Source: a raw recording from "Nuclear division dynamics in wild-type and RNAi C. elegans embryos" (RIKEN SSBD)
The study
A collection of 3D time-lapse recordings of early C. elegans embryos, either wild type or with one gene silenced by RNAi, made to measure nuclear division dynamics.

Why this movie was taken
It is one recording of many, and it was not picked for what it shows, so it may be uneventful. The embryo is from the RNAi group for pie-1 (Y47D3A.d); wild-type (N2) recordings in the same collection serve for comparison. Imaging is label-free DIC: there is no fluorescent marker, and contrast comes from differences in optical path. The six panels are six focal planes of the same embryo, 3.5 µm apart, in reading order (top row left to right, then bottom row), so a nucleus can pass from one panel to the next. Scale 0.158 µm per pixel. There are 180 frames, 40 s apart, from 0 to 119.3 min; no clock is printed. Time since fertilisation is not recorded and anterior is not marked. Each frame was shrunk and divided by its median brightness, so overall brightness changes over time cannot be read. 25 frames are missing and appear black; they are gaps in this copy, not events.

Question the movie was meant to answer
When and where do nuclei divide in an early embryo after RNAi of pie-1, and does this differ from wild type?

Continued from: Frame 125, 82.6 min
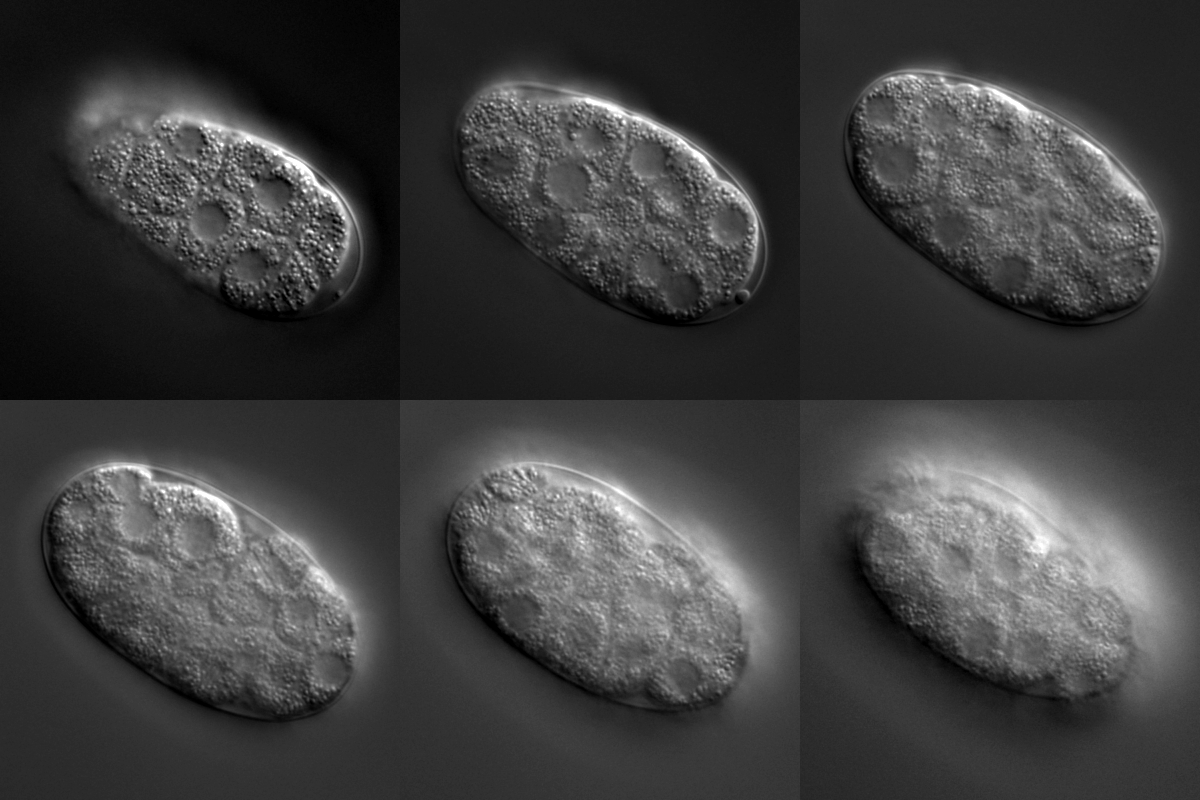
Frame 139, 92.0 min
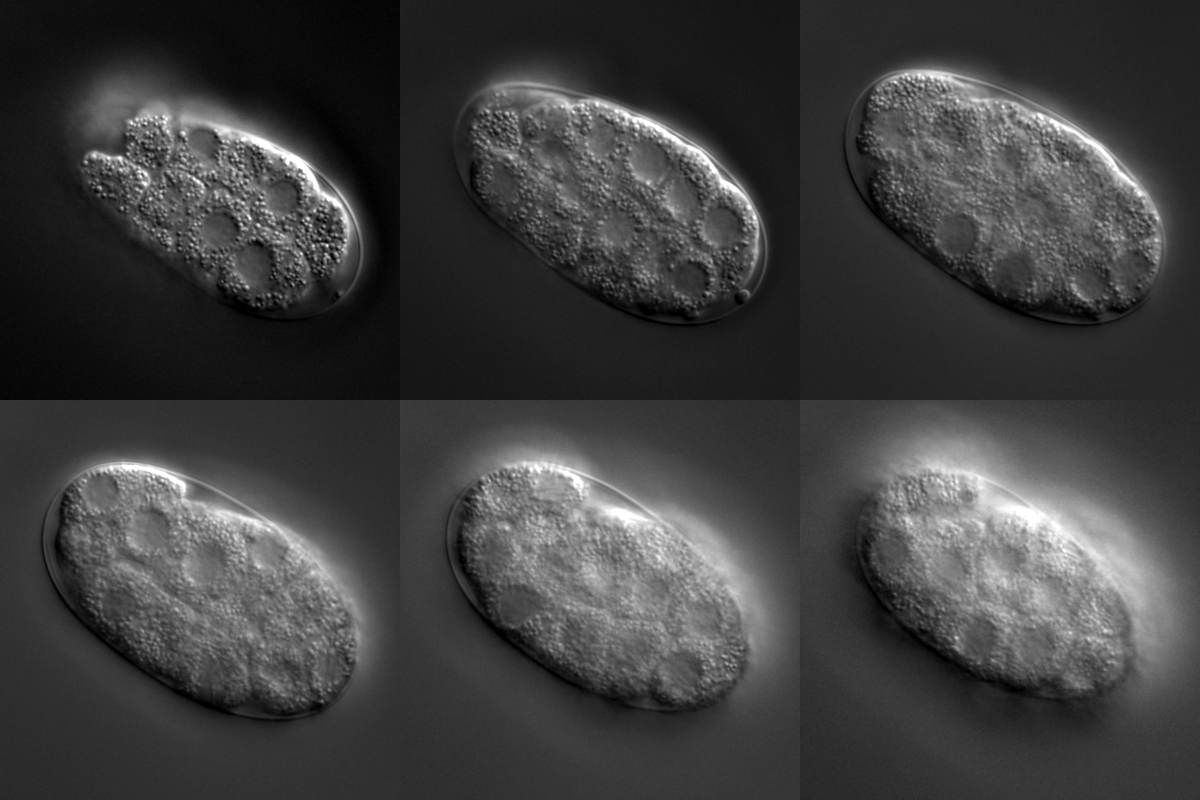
Two processes now overlap: the C daughters are dividing, and the E daughters appear to be starting gastrulation. Two large posterior nuclei, probably those of Ca and Cp, persisted to 87.3 min but were gone by 90.6 min. By 92 min clefts separate rounded, granular lobes at the posterior surface, as expected in cytokinesis. That is about 25 min after C's own breakdown, roughly the wild-type pace.

The E nuclei remain intact while their domed surface has flattened and then hollowed, leaving a widening gap under the eggshell. In wild type, apical myosin contraction draws Ea and Ep inward during their long interphase; that probably explains this change, although repacking contributes. A posterior cell, probably P4 or D, has advanced along that flank toward the gap. Smaller nuclei in front of E after 86 min support completed MS-daughter divisions.

AB nuclei persist over 20 min after their last breakdown, so their cycle has lengthened; deeper anterior notches suggest rounding. No early P4 division or clear pie-1 timing defect is evident.

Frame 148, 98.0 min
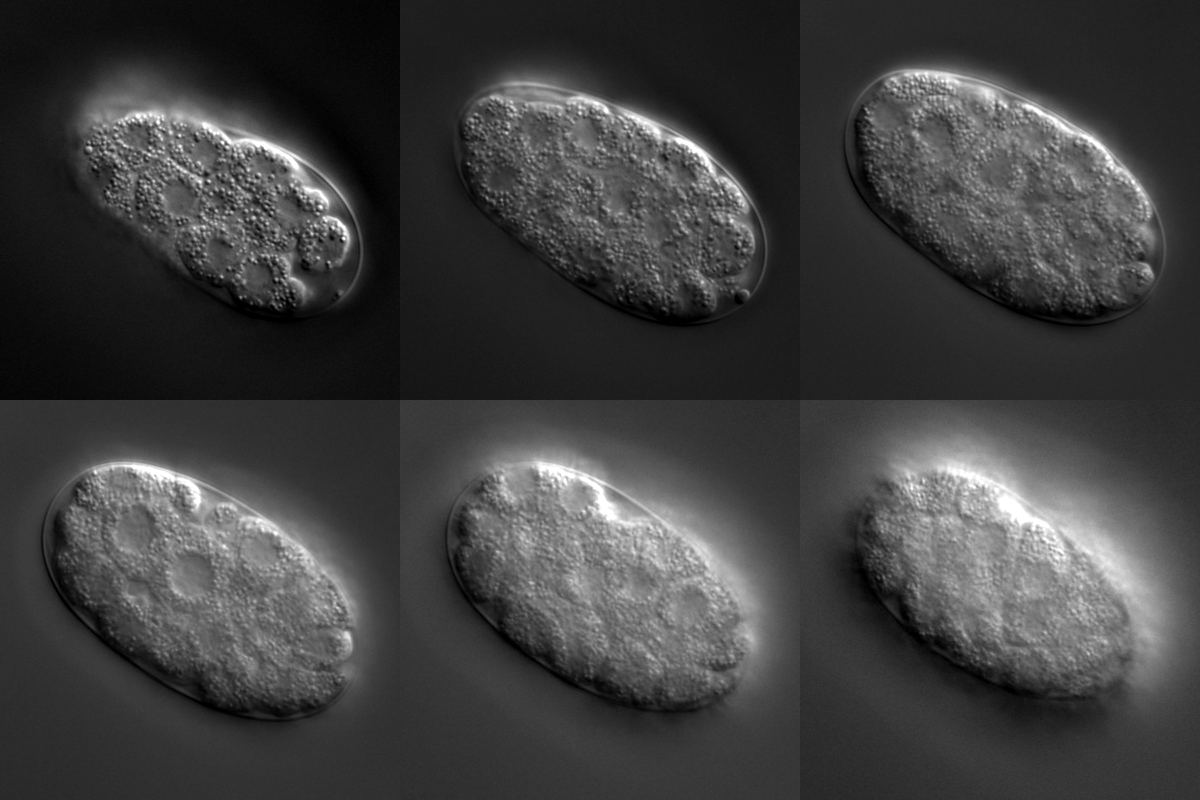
The AB lineage has entered its next synchronous division, from 16 toward 32 cells, while the C granddaughters return to interphase. Anterior AB cells still held large nuclei at 94 min. By 97.3 min most of those discs were gone from the shallow and middle planes, and deep clefts had freed small rounded lobes beside the polar body, as expected from mitosis and cytokinesis. Breakdown came about 25 min after the last, against roughly 18 before, so the AB cycle is lengthening, as in wild type. Clear areas in some lobes could be spindle poles or re-forming nuclei.

At the posterior surface, the C-derived lobes flattened together and discs, probably their daughter nuclei, grew.

The two E nuclei stay intact and lie beneath the surface hollow. From about 93 min the two P3 daughters lie in a row along that flank, each with its own nucleus; the front one, probably P4, overhangs the rear edge of the hollow with D behind it. In wild type P4 moves forward toward the gastrulation cleft by blebbing (PMC3583717). A small lobe, perhaps MS-derived, occupies the front edge. This supports ingression of E with neighbours closing over it, though cover is incomplete. Neither P3 daughter has divided, so no pie-1 timing change shows.

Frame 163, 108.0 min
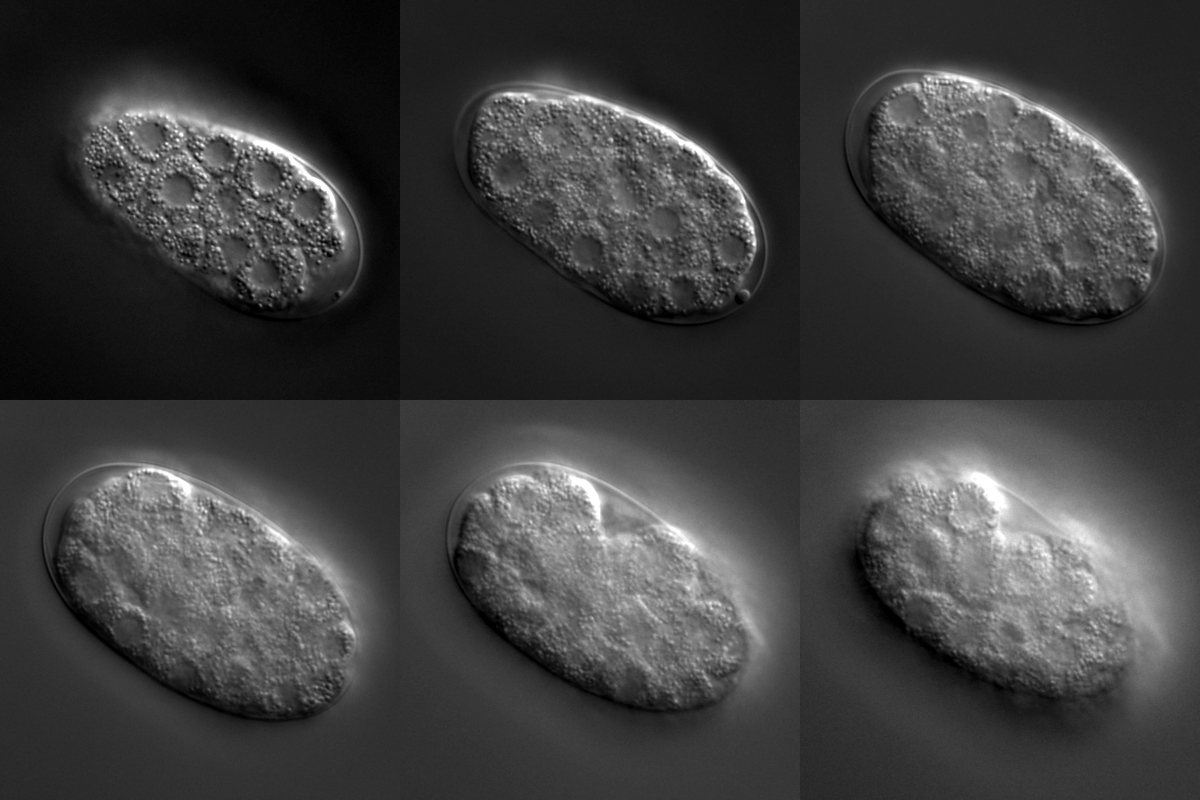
The E daughters have entered mitosis after their long interphase, while the AB cells, probably about 32, have finished dividing and are back in interphase. Both E nuclei were still clear at 100 min beneath the surface hollow. They lost definition between about 100.7 and 103 min, leaving granular cytoplasm, and smaller discs appeared near the posterior one's place by about 105–107 min, probably daughter nuclei. That breakdown came about 42 min after E's own and 22 min after the MS daughters'; wild type shows a 42-min cycle and a 19-min gap (PMC4152275). The gut lineage's slow clock therefore looks normal.

The small anterior AB lobes sank back into a smooth surface by about 102.6 min as mitotic tension fell, and round nuclei grew in many smaller cells through 108 min.

On the ventral flank, the shallow hollow became a steep-walled cleft, most clearly after 104.6 min, fitting continued inward movement of E. The cell at its rear, probably P4, bulges over it with an intact nucleus, but neighbours have not sealed the gap. The nucleus of the cell behind, probably D, has become indistinct by 108 min, so D may be entering mitosis.

P4 has not divided 36 min after its birth, which fits its wild-type pause, and no clear pie-1 timing defect appears.

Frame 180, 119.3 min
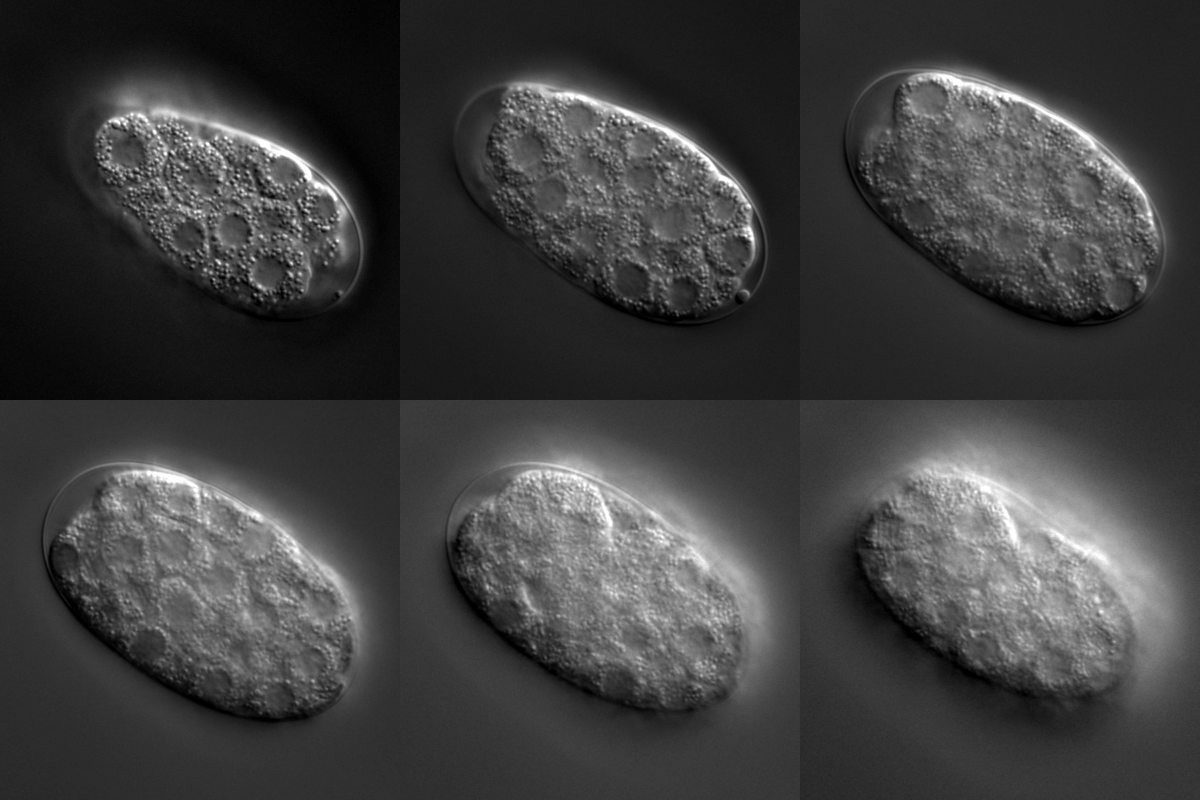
The gastrulation cleft over the presumed E cells is closing, probably as neighbouring cells move together over the ingressed gut precursors. The gap narrowed and became shallow in the fifth plane between 108 and 113.3 min. The deepest plane still showed a broad dip at 115.3 min, but by 119.3 min both planes have only a narrow crease. Contact and adhesion between the advancing neighbours could explain this, though repacking also contributes.

At 108.7–109.3 min a notch opened in the posterior surface behind the cell that overhangs the cleft, leaving two lobes with separate clear areas. D has probably divided, some 36 min after it was born, although an existing border coming into view could look similar.

Several granule-free nuclei become clearer in the middle planes by 117.3–119.3 min. Those beneath the crease are probably E granddaughters.

AB nuclei remain large and intact over 20 min after their last breakdown, fitting a still-lengthening cycle. The embryo has drawn back from the posterior shell, probably through cell rearrangement.

The cell behind the crease, probably P4, still shows an intact nucleus 47 min after P3 divided, as expected for the wild-type P4 pause. The movie ends with no clear pie-1 timing defect among these cells, but cannot exclude altered germline fate.

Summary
The embryo cleaves rapidly from maternal supplies. PAR polarity makes unequal daughters, and each lineage runs its own cell-cycle clock. The pronuclei centred by 1.3 min, and the zygote divided at 6–8.7 min into a larger AB and a smaller P1. AB lost its nuclear outline by 18 min and P1 by 22 min, and four cells were present by 24.7 min. ABa and ABp then broke down together by 34.7 min, EMS by 40 min and P2 by 44 min.

Later AB rounds began near 51, 70 and 96 min, so the cycle lengthened from about 16–17 to 26 min. E and MS entered mitosis at about 59 min, C by 64, P3 at about 70, the MS daughters at about 80, the C daughters at about 90 and the E daughters at about 102 min. D probably divided near 108 min, while the probable P4 kept its nucleus to the end. Cells rounded as they neared division and flattened against neighbours afterward, probably through changing cortical tension. From 92 min the surface over the E cells hollowed. It formed a deep cleft by about 105 min and had mostly closed by 119.3 min, which fits gut-precursor ingression.

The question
This movie answers it fairly well for timing and partly for the comparison. Division order can be read through the E daughters: AB before P1, AB daughters before EMS before P2, E/MS before C before P3, then the daughters of MS, C and E. D's division and P4's pause are probable. This order matches wild type. C preceded P3 by six to seven minutes, giving no sign of the nearly synchronous MS/E-like timing a fate change might bring. The E daughters took about 42 min and the MS daughters about 21, against 42 and 22–24 in published wild type (PMC4152275), so lineage clocks outside P2 look normal. One early difference is possible: P2 broke down about four to five minutes after EMS, against about two and a half in one wild-type recording (N2_030131_01). Temperature and single embryos limit that comparison, knockdown was not verified, and altered germline fate remains possible.

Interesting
1. The embryo rolled within its shell as ABa and ABp entered mitosis (34.7–35.3 min), and probably again in the same sense by 46 min. Spindle elongation under compression or chiral cortical flow, which AB-lineage cells show when they divide (PMC7394549), could drive this. The first roll is clear, the repeat moderately so. Testing: vary compression, and compare handedness after depleting a chirality regulator.

2. P2 lagged EMS by four to five minutes here and by about eight in a second, slower pie-1 RNAi embryo, against about two and a half in one wild type. Loss of PIE-1 might slow P2, but a generally slower or cooler embryo could do the same; in the slower embryo P1 also lagged AB by about nine minutes, before PIE-1 would be concentrated in P2. The lags are measured, the cause is a guess. Testing: compare EMS–P2 and AB–P1 lags across all pie-1 and wild-type recordings, scaled to AB cycle length.

3. The cleft over the E cells stayed open for much of 92–113 min, and the embryo withdrew from the posterior shell. E cycle length was normal, so slow sealing, if real, more likely lies with the covering cells, including the P3 daughters at its rear. I am fairly sure of the cleft, but a link to pie-1 is a guess. Testing: compare closure times with wild type using membrane, end-1 and P-granule reporters.

